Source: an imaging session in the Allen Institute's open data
# A motor cortex neuron that earns water without keeping time

For seventeen minutes, one neuron in the motor cortex of a mouse controlled a water spout. After a tone, the cell had ten seconds to pull the spout within reach of the tongue. It succeeded on five of the first ten trials and on 72 of the next 74. One might conclude that the mouse had learned to fire the cell on command.

The cell's activity suggests something simpler. It produced large, irregular bursts about seven seconds apart, as often just before the tone as just after it. It went on bursting between trials, when bursts often only postponed the next drink, and it went on at the end, when the mouse had nearly stopped collecting its water. The event that clearly interrupted it was drinking, which also dimmed most of the cells recorded around it. In this session, success came from a generally more active neuron and a forgiving rule.

## The circuit and the task

Layer 2/3 of motor cortex is a recurrent network of excitatory pyramidal cells and inhibitory interneurons. It combines input from sensory cortex, frontal cortex and thalamus, and passes the result to the deeper layers that send commands out of the cortex. In ordinary movement, nobody knows exactly what any one of these cells contributes. A brain-computer interface removes that uncertainty, because the experimenter decides which neuron matters and what its firing does. Daie and colleagues (2026, bioRxiv preprint), who developed the task used here, report that mice raise the activity of such a "conditioned neuron" within minutes, and raise it more than that of surrounding cells.

This mouse was a 21-week-old female, head-fixed in a tube, whose cortical excitatory neurons made the calcium indicator GCaMP6s. A two-photon microscope viewed primary motor cortex 125 micrometres below the surface, in the upper part of layer 2/3. Twenty hand-picked cells could be followed throughout: the conditioned neuron and 19 others in the same 0.8-millimetre field, here called its neighbours. They were recorded for about four and a half minutes at rest and then for 87 trials.

Each trial began with the spout drawing back and a tone. The spout then stepped toward the mouth whenever the conditioned neuron was brighter than a fixed threshold, and stepped faster the brighter it was. The threshold lay close to the cell's median brightness at rest. Nine steps, about six millimetres, brought the spout within reach, and a lick then released water. The spout followed the cell with a half-second delay added by the apparatus (correlation 0.65, against at most 0.13 for any neighbour). After a reward, the cell had to fall below threshold again before the next tone could sound, two seconds later.

The mouse typically licked 0.12 seconds after the spout arrived, so it seems to have known the apparatus, but its training history is not recorded. Below, "the plateau" means trials 11 to 84, after the early misses and before the mouse began leaving its water. A cell's baseline is the level it stays under for a fifth of the task.

## The neuron started slowly, then rose above its resting level

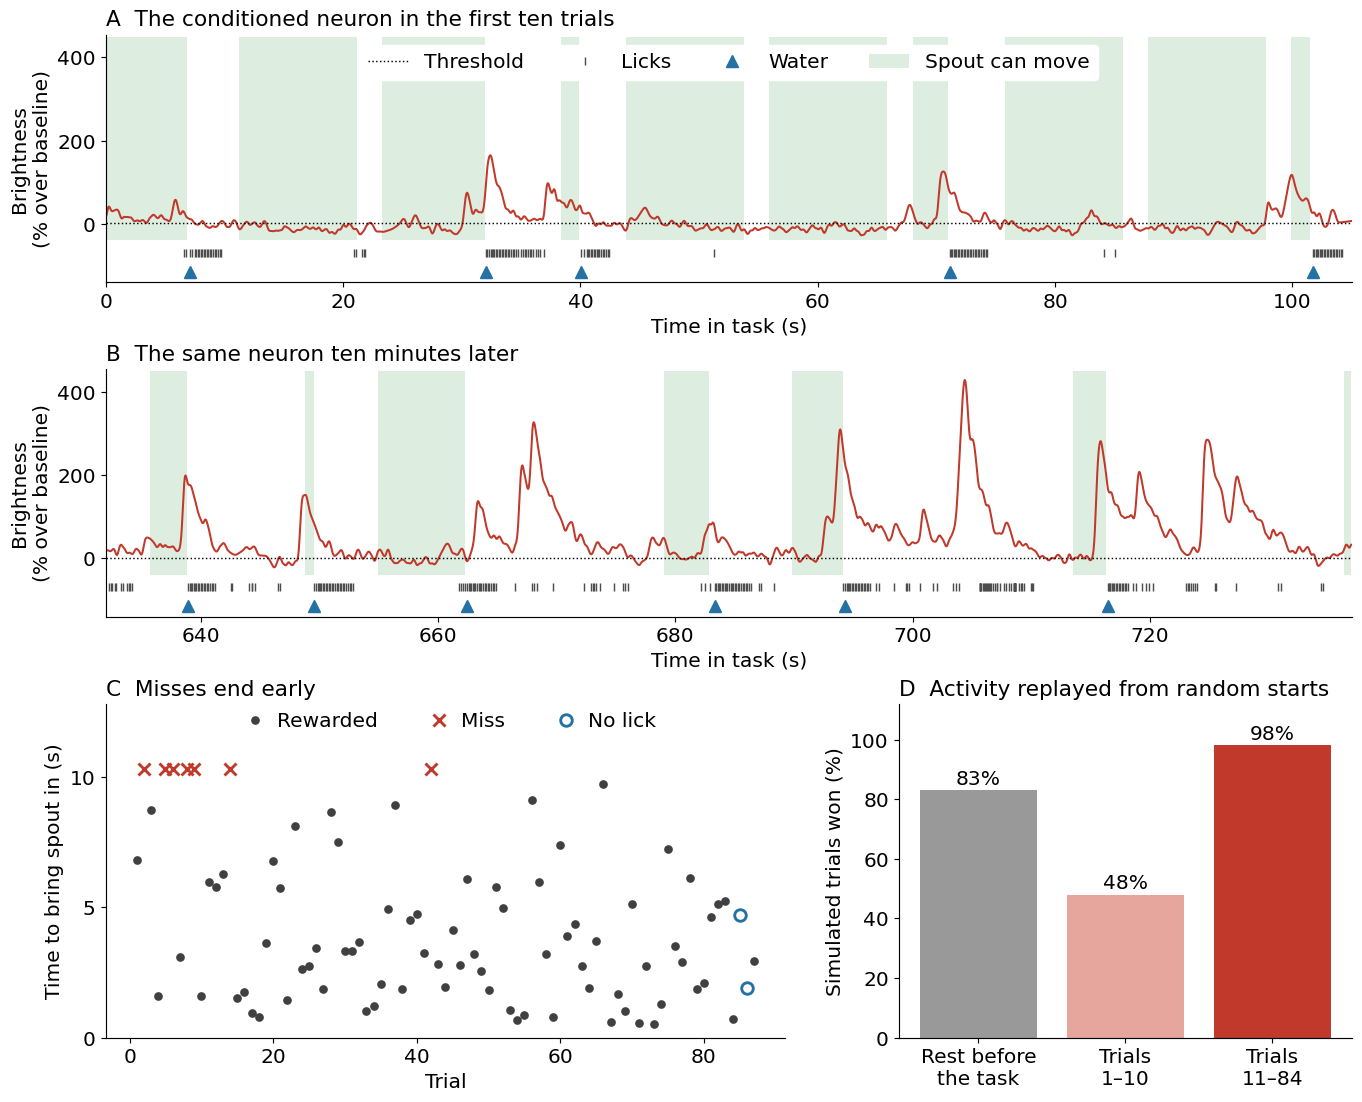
The conditioned neuron's activity came in large, separate events. Counting abrupt rises of at least half its baseline brightness, it produced 120 during the task. The median event added 134% of baseline and the largest, in the unusually active stretch shown in panel B, added about 400%. Events rose in about half a second and decayed with a time constant of 1.2 seconds. On the plateau they came a median of 6.9 seconds apart, and the brightest fifth of the time held 63% of all signal above threshold. They are probably bursts of several spikes, since imaging of this kind misses most isolated spikes (Huang and colleagues, 2021, eLife).

The cell burst 5.0 times a minute at rest, three to five times a minute in the first ten trials, and 7.4 times a minute on the plateau. Those rates rest on few events, and none of the differences is statistically secure by itself. Burst size changed little, from a median of 124% at rest to 141% on the plateau. Mean brightness was 10% below the resting level in the first ten trials, a shortfall within reach of chance, and a reliable 19% above it on the plateau. The change came roughly two minutes into the task. The image shifted back to centre by a micrometre or two at about that time, but the cell's quiet stretches had been just as dim before it drifted off. From then on, the spout took a median of 3.3 seconds to arrive, with no reliable further speeding.

How much did the cell need to change? A simple model of the spout, which reproduces the outcome of 85 of the 87 real trials, can be driven by any stretch of the cell's activity. Resting activity, recorded before the task began, would have won 83% of trials (roughly 70 to 95%, depending on the model's details), in a median of 5.0 seconds. Activity from the first ten trials would have won 48%, and plateau activity 98%, in 2.8 seconds.

Much of the climb in success therefore made up ground lost at the start. Even the remainder need not have been the cell's own doing. The median neighbour was 9% brighter on the plateau than at rest, and a brightening of that size, whether neural or optical, would alone have lifted resting activity to about 97% success. The cell's own gain showed mainly in speed. The slow start could reflect a change of state when tones and spout movements began, or merely a chance lull in a cell that bursts only a few times a minute. One session cannot tell these apart, or show that reward caused the later rise.

## A small lift between bursts was enough to win

Because the threshold sat near the cell's ordinary brightness, small fluctuations also moved the spout, including mere measurement noise. Single readings scattered by about 14% of baseline, and the spout kept stepping even when the cell's average lay just under threshold. Even the seven missed trials collected five to eight of the nine steps required. Away from bursts, the spout crept at 0.74 steps per second in the first ten trials and 1.10 on the plateau. Finishing in ten seconds takes 0.9. A modest change had carried the cell from just short of that pace to just beyond it. Of the 80 trials in which the spout arrived, 14 had no detected burst driving it, and these took a median of 5.5 seconds.

The cell's floor, its brightness in its quietest moments, rose by 13% between the opening trials and the plateau. The median neighbour's floor rose by 5%. Part of the lift may therefore be shared background light from surrounding axons and dendrites, or slow optical drift. The rest could be scattered single spikes and the tails of earlier bursts.

The lift does not explain everything. With it subtracted, plateau activity would still have won 66 of the 74 trials. The cell had two overlapping routes to water, and once it had both, little pressure remained to time its bursts well.

## The bursts showed no sign of following the tone

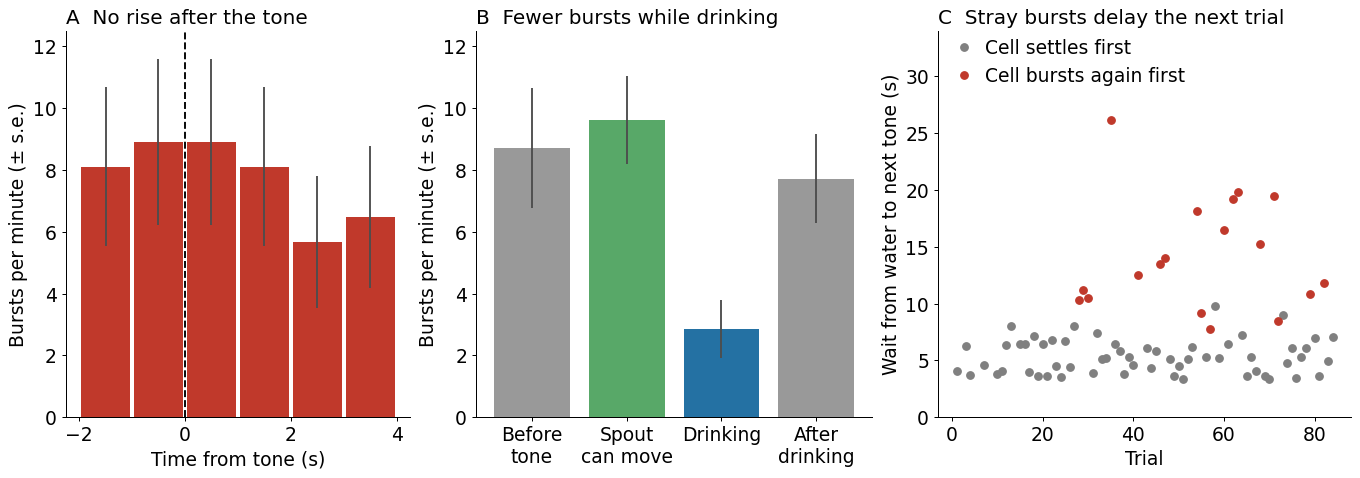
On the plateau, the conditioned neuron began 21 bursts in the two seconds before the tone and 21 in the two seconds after it. It burst 9.6 times a minute while it could move the spout, 8.7 times a minute just before the tone, and 7.7 times a minute in the remaining wait after drinking. These counts leave room for a moderate preference for the trial period, but show no sign of one.

Moving the tones to arbitrary times made no difference to simulated performance. The same activity then won 72 of 74 trials (95% range, 70 to 74), just as the real mouse did, and no more slowly. The fastest trials, which look most like skilled responses, were head starts, as the spout's delay almost requires. In 14 of the 15 trials completed within 1.5 seconds, a burst had begun before the tone sounded.

None of the 20 cells changed reliably in the second after the tone. For the conditioned neuron this may partly reflect how it was picked. Daie and colleagues deliberately choose cells with weak responses at trial onset, and they too find that these cells change little in the early part of the trial. Here such a cell reached near-perfect performance without acquiring a detectable response. A plausible mechanism is a sustained increase in excitatory drive, or a decrease in inhibition, which makes bursts more likely in and out of trials alike.

## Stray bursts cost the mouse time

Of the 106 bursts on the plateau, 60 began when the cell had no control of the spout. Those just before a tone were useful. Those soon after a reward were costly, because they kept the cell above threshold and so held up the next trial. The wait from water to the next tone was a median of 5.2 seconds when the cell simply settled, and 13.0 seconds when it burst again first. The longest wait was 26 seconds.

The cell did not come to avoid this. Such bursts followed almost none of the first 21 rewards and 18 of the next 56, although that dividing line was drawn after seeing the data. The reward rate rose from 2.8 a minute in the first ten trials to 5.8 in trials 11 to 27, then slipped to 4.9. On the plateau the mouse spent 64% of its time between one reward and the next tone, drinking or waiting for its own neuron to go quiet.

Daie and colleagues found that the interval between trials lengthened by about a second on average as conditioned neurons became more active. Here the mean wait grew from 4.5 to 7.6 seconds. One guess at why this persists is that the two consequences of a burst are unequally easy to learn from. A useful burst is followed within about a second by a moving spout and water. A harmful burst is followed by nothing the mouse can sense, only a longer silence.

## Drinking quieted the neuron and dimmed its neighbours

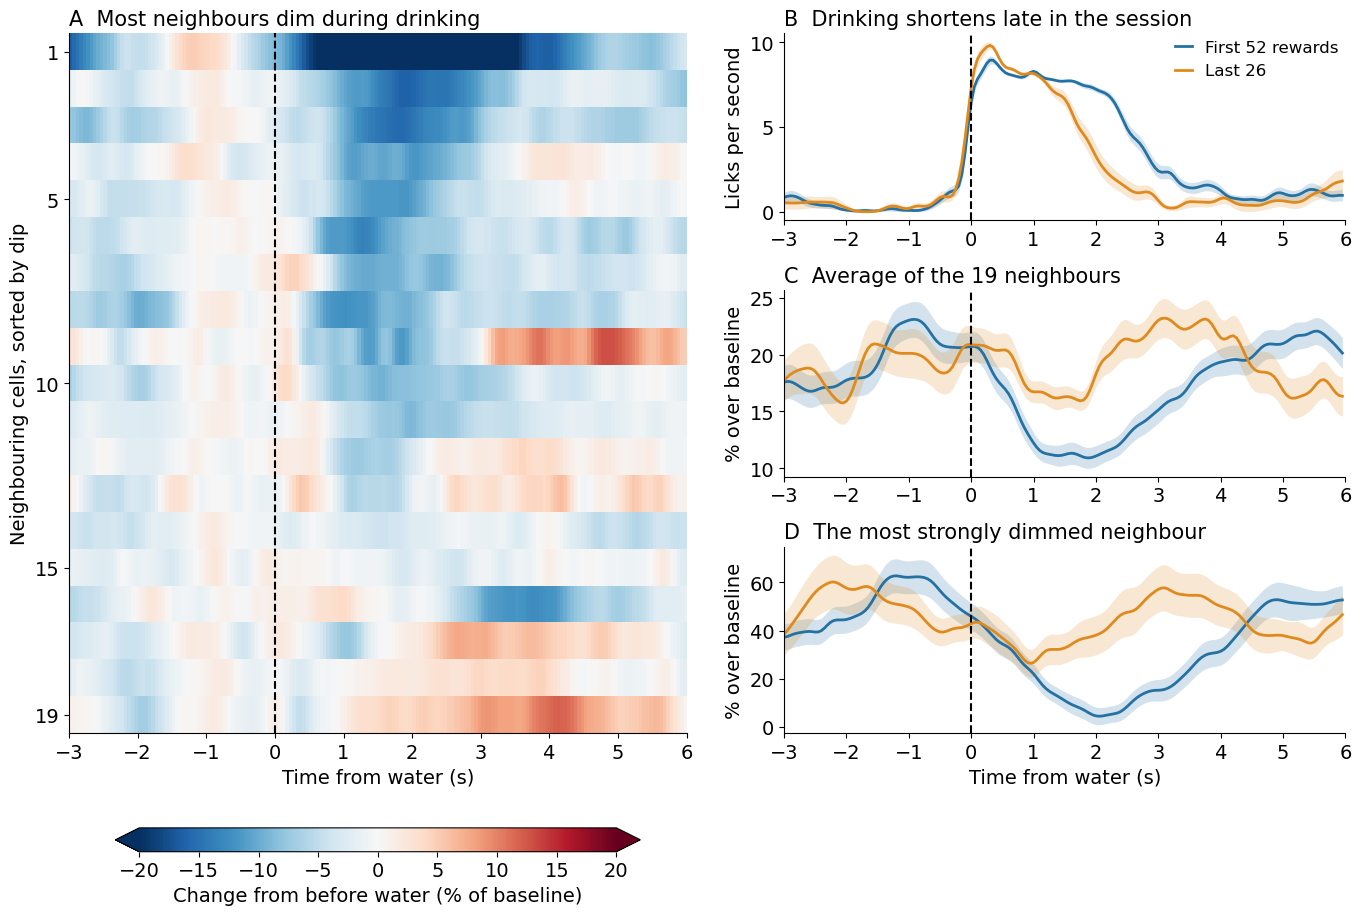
After each reward the mouse licked about eight times a second for a median of 2.5 seconds. During these bouts the conditioned neuron burst 2.9 times a minute, against 8.8 at other times. Rewards tend to follow bursts, so this could have been an ordinary pause after firing. But the cell's behaviour at matching delays after other bursts predicts about 27 bursts during drinking, and only nine occurred.

The neighbours dimmed too. Comparing 1 to 2.5 seconds after water with the 1.5 seconds before it, 11 of the 19 fell by more than chance allows and none rose. The average fall was 7.6% of baseline, and the largest was 35%. Alternate trials gave nearly the same pattern across cells (correlation 0.93). When licking stopped, nine neighbours brightened reliably and one dimmed.

About half of the dip is the fading of activity that preceded the reward. It averaged only 3 to 5% on the 27 trials in which the conditioned neuron was least active beforehand. Yet eight neighbours fell reliably below their own session averages during drinking, while three stayed slightly above theirs. Sideways movement of the brain is an unlikely cause. Licking shifted the image by only about 0.2 micrometres on average, rapid image motion explained at most 3% of any cell's variance, and the dip survived allowing for it. Changes in focus, blood volume or background light could contribute to the shallow dips. They would not easily remove large, discrete bursts.

Whether licking alone has this effect is unclear. Unrewarded bouts produced no dip, but at a median of 0.7 seconds they may have been too short to show one. A reasonable guess is that these cells are driven by movements or postural adjustments of the body, which stop while the mouse settles to drink. Active inhibition recruited by reward would look the same in these signals.

## The dip faded late in the session

Over the first 52 rewards, drinking bouts lasted a median of 2.7 seconds and the neighbours dipped by 10%. Over the last 26, bouts lasted 1.9 seconds and the dip, measured at the same delay, was 2%. The most strongly affected neighbour had been dimming for a full two seconds after water. Now it turned upward after one. Shorter licking is only part of the reason. Between 1 and 1.5 seconds after water, in bouts still under way, the dip had shrunk from 10% to 4%, which suggests a slow change of state. Satiety is the obvious candidate, although the image was also drifting by about two micrometres over this period.

In the last three trials the mouse nearly quit. The spout arrived each time, after about five, two and three seconds. Twice the mouse never licked, and the third time it waited 7.6 seconds. Through that final minute the conditioned neuron burst eight times, and its mean brightness stayed within about 2% of that in the preceding fifteen trials. The neighbour most affected by drinking lost 27% of its brightness, falling lower than in any minute of the plateau, while the median neighbour lost 4%.

Three trials are only an anecdote, but they agree with the bursts' apparent indifference to the tone. One cell in this field may have followed the animal's engagement. The cell that controlled the water carried on whether or not the mouse collected it.

## The conditioned neuron was only loosely tied to its neighbours

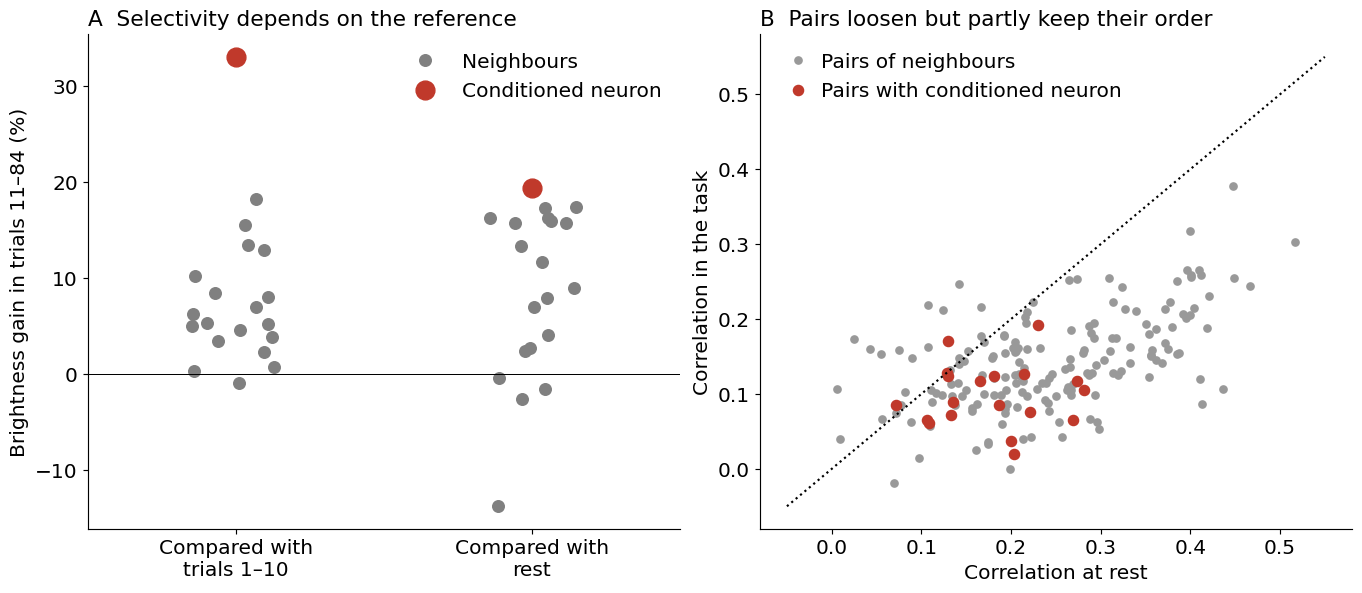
From the first ten trials to the plateau, the conditioned neuron brightened by 33%. That was the largest gain of the 20 cells, against a median of 5% for its neighbours, and it matches the selective change reported for this task. Other yardsticks are less flattering. Relative to rest it still ranked first, at 19%, but seven neighbours gained 16 to 17%. Relative to the size of each cell's own fluctuations, its gain from the opening trials ranked second.

The neighbours' gains over rest, however, were mostly a raised floor. The signal riding above the floor, a closer guide to firing, grew by about half in the conditioned neuron. It was unchanged in the median neighbour and grew by no more than about 30% in any. The quiet start exaggerates the cell's lead in mean brightness, but its rise in activity appears to have been selective.

From moment to moment, the cell acted largely alone. Around the onset of its bursts it brightened by 90% of baseline on average, while its neighbours brightened by 5%, a rise that was reliable in 12 of them but small. All 19 together predicted no more than 3% of its variance in held-out stretches of the task. That was the lowest of any cell, and the typical neighbour's figure was 10%. The bursts were thus not field-wide surges. This matters because mice of this genotype occasionally show widespread epileptiform events (Steinmetz and colleagues, 2017, eNeuro).

Over fractions of a second, the whole group was less synchronous in the task than at rest. The mean correlation between pairs fell from 0.24 to 0.14, and 88% of the 190 pairs declined. Pairs that were more closely coupled at rest tended to remain so (correlation 0.53 between the two patterns). Slower fluctuations stayed about equally shared: averaged over two seconds, the correlations were 0.19 and 0.17. Alert cortex is generally less synchronous than resting cortex, so one possibility is that arousal weakened brief shared fluctuations while stable common inputs preserved the ordering. Shared background light contributes to these correlations, and they should not be read as synaptic connections.

## What the session leaves open

These results come from one mouse and a small, hand-picked set of cells, many of them dim. Body movements and pupil size were not available and there was no running wheel, so each burst may have accompanied a movement that went unseen. The mouse could have learned to make that movement more often, or local synapses could have changed, as the connectivity measurements of Daie and colleagues suggest happens in this task. Nothing here separates those possibilities from a simple rise in arousal.

The session does show how little a neuron must do to satisfy this rule. A cell that would already have won about four trials in five became a fifth brighter than at rest, among neighbours that themselves brightened by nearly a tenth. It then won nearly all of its trials without any detectable regard for when they began.

